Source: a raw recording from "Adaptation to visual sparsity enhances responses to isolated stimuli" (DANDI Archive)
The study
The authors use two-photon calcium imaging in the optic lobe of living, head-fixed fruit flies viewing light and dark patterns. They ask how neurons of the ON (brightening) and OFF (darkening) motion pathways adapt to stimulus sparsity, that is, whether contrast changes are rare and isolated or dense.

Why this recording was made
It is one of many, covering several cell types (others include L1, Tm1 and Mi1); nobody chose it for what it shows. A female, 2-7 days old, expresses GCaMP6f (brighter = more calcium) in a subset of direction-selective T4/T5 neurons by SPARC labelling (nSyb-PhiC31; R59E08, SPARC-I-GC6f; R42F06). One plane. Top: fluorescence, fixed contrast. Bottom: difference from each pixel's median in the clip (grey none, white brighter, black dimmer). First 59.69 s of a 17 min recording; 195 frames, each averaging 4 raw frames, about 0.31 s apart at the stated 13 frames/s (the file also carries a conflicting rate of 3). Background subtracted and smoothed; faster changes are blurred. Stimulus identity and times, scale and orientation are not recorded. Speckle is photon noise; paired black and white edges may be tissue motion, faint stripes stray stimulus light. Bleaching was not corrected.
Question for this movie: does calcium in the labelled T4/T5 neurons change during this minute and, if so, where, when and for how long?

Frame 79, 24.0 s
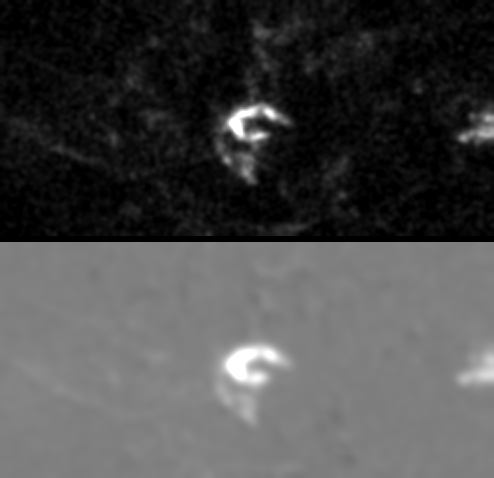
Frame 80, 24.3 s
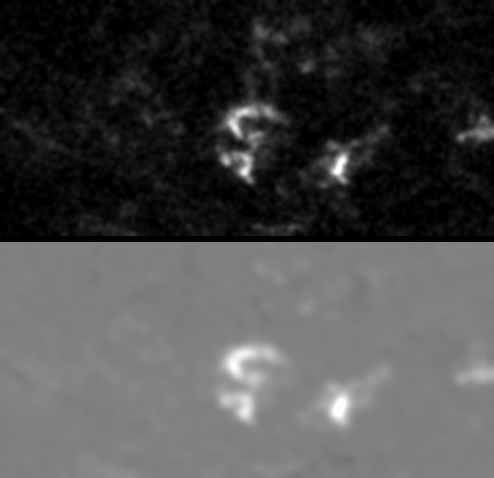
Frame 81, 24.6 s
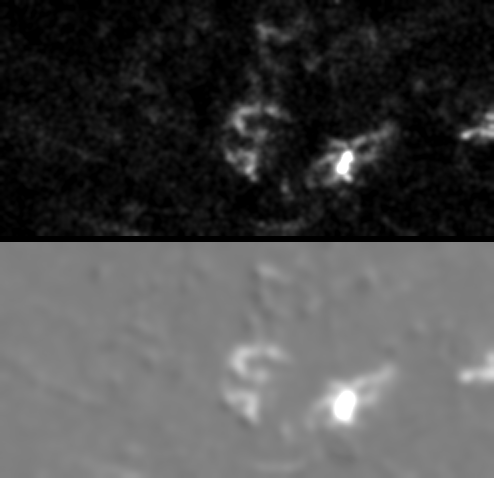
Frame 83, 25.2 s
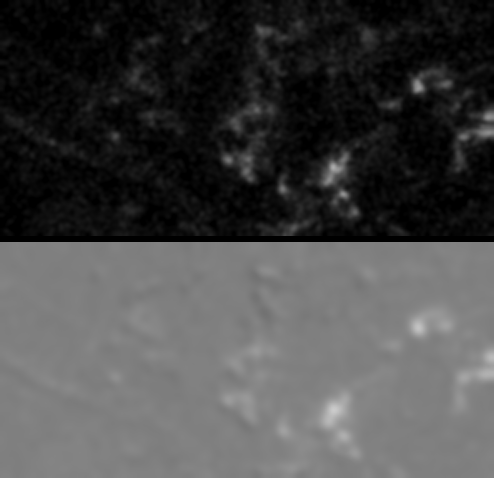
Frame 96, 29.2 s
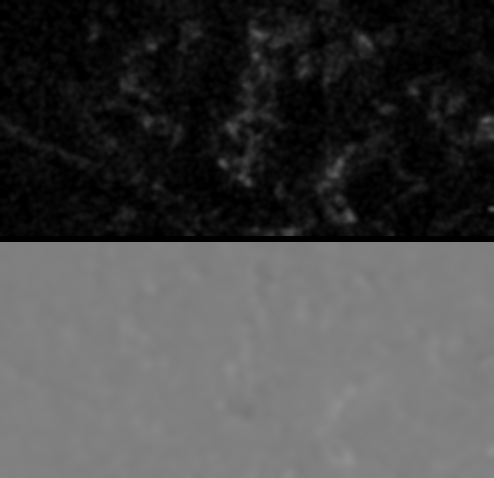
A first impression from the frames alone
The hook and arch follow a polarity-by-direction rule that matches static edge orientation, not one motion direction or one contrast sign. Seen: the hook loads strongly at 23.7-24.3 s (outward wave, stray-light noise falling) and at 34.5-35.1 s (inward wave, noise rising), with nearly the same shape. It is at most faint in the outward brightening wave (11-13.5 s) and shows no clear response in the inward darkening wave (45.5-47.7 s). The arch is raised at 24.9-25.2 s and 32.9-33.8 s, and is not noted in the other two waves. Known: a T4 or T5 cell normally prefers one polarity and one direction. Inference: a dark edge moving outward and a bright edge moving inward share the same luminance gradient, bright on the outer side and dark on the inner side. A neurite selective for that gradient would give this pattern whatever the motion direction. The ordinary alternative is overlap of a T4 and a T5 process with opposite preferred directions, but two overlapping cells would have to produce almost the same hook twice. Each condition occurs only once here.

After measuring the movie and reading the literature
Neurite answers two edges sharing one light-dark layout
In a fly's motion-vision circuit, a hook-shaped nerve branch lit up with the same shape for what appear to be a darkening sweep one way and a brightening sweep the other way, but each sweep was seen once, and whether it is one cell is untested.

T4 cells report moving bright edges and T5 cells moving dark edges, each preferring one direction (established knowledge). The first reader saw a hook-shaped neurite that seems to break this rule. What it needs first is missing: no stationary edge is identified, each condition occurs once, and neither stimulus log nor tracing is available.

The response itself is there. Hook calcium rises from 143 +/- 19 units to at least 1558 at 24.0 s and at least 1722 at 34.8 s, but to only 232 and 249 in the other two sweeps. The arch shows the same pairing less equally, 403 and 1283 against 114 and 167. Averaging and smoothing cannot create such local events, though clipping hides amplitude differences.

The sweeps are inferred. Background noise, which follows stray screen light, rises, falls, rises and falls on one schedule in all three T4/T5 flies, and Mi1, an ON cell, follows the same proxy in its own movie. Activity runs left to right in the first two sweeps and right to left in the third in rec_16123815 (r=+0.83, +0.81, -0.84), but its fourth disagrees with the main movie (+0.77 against -0.67), and the main movie's middle two are weak. If this reading holds, the hook answers a dark edge one way and a bright edge the other, both with dark on the same side.

Is it one cell? The hook's shape matches between sweeps (0.95) as well as within them, and the measure separates some overlapping processes (-0.39, 0.13). One neurite with a bouton in rec_16123882 repeats the pairing: 126 and 160 units against at most 24 and 15. That makes three structures in two of three flies; rec_16123815 has none. Against this, among 114 bright maxima, eight show matched shapes for other wave pairs, and none for the complementary pair expected of the opposite gradient. Shape matching is therefore not specific, and two closely apposed cells, a T4 and a T5, remain a serious rival (about 0.33).

The best explanation, at about 0.42, is known circuitry: T4/T5 receptive fields have subunits with opposite ON and OFF responses (PMC8371135). An edge dark over one and bright over the other drives both, whichever way it arrived; that step is my inference. Polarity-dependent reversal is known for reverse-phi stimuli (PMC5737883), though that paper calls T4/T5 edge responses precisely polarity-specific. The source abstract says direction-selective cells respond to both polarities of sparse stimuli; the paper could not be read.

The response pattern is confirmed for the hook and, less equally, the arch. Selectivity for a static edge orientation is not tested. Repeats in the full 17 minutes, with the stimulus log, would decide.

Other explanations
1) A T4 and a T5 process with opposite preferred directions, unresolved in one optical section: ~0.33. For: sparse labelling is not single-cell, cells are crowded (triangle answers A, B and C), and same-shape responses to both polarities in one direction also occur (rec_16123815 (192,323) A+B r=0.89, (223,275) C+D r=0.82). Against: hook match equals its within-wave match; the same pair appears in the arch and in another fly.
2) An off-target orientation- or edge-selective neuron, or the source's both-polarity response to isolated stimuli: ~0.15. For: the sweeps look like rare, isolated edges. Against: a simple both-polarity response would not reverse direction.
3) Direction or polarity misread: ~0.09. For: main-movie slopes of B and C are weak, and D in rec_16123815 has the wrong sign. Against: A-C in rec_16123815 are clear; polarity is calibrated on Mi1.
4) Motion, display or processing artefact: ~0.01. The events are local and 74-83 SD. Averaging four raw frames and 1 px smoothing cannot create them, but can hide small shape or timing differences between two cells; clipping hides amplitude differences; the one-minute excerpt is why each condition occurs once.

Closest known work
Nearest opened: PMC8371135 (passages): T4/T5 contrast-opponent subunits. Same: predicts sensitivity to a light-dark layout. Differs: T5 inputs and model; no such pairing of calcium edge responses in the passages read. Left as new: large calcium responses of the same process shape to opposite-polarity edges in opposite directions, 3 structures.
PMC5737883 (passages): T4 and, weakly, T5 dendrites give null-direction reverse-phi responses at low speed. Same: polarity change inverts preferred direction. Differs: alternating-contrast stimuli; calls T4/T5 edge responses precisely polarity-specific.
PMC13211874 (passages): sorts T4/T5 terminals by ON and OFF edges; pixels with contrast index below 0.5 are left out of receptive-field analysis, so terminals like these could be dropped. No such rule in passages read.
PMC6917495 (passages): T5 receptive field from flashed bars; no direct test.
From memory, not opened: Gruntman et al. 2021 on non-preferred contrast responses in T4/T5 (searched, not found) and Agrochao et al. 2020 on stationary illusory-motion patterns. The first may already report this.

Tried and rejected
Edge position from the noise proxy, to test whether hook and arch fire at the same edge location in B and C: scatter between movies too large (arch 0.18-0.39 and 0.13-0.49). Pixel overlap against random shifts: B+C exceeds chance in the main movie (1105 against 379) but not in rec_16123815 (p=0.20), and A+C is also raised in the main movie (A+B p=0.06), so it does not isolate the rule. Apparent B+C pixels at (93,140) in rec_16123882 are the border of two clusters (r=-0.39); B+C at (197,349) there has r=0.15. The edge neurite at (116,493) scores B+C (r=0.96) but is on throughout both bright periods, so it is not counted. Same-shape pairs of other kinds (r>=0.8): A+C at 3 main maxima and 1 in each other movie; B+D 1 (main); A+B 1 and C+D 1 (rec_16123815). A+D: 3 maxima, all in rec_16123882, r=0.01-0.68.

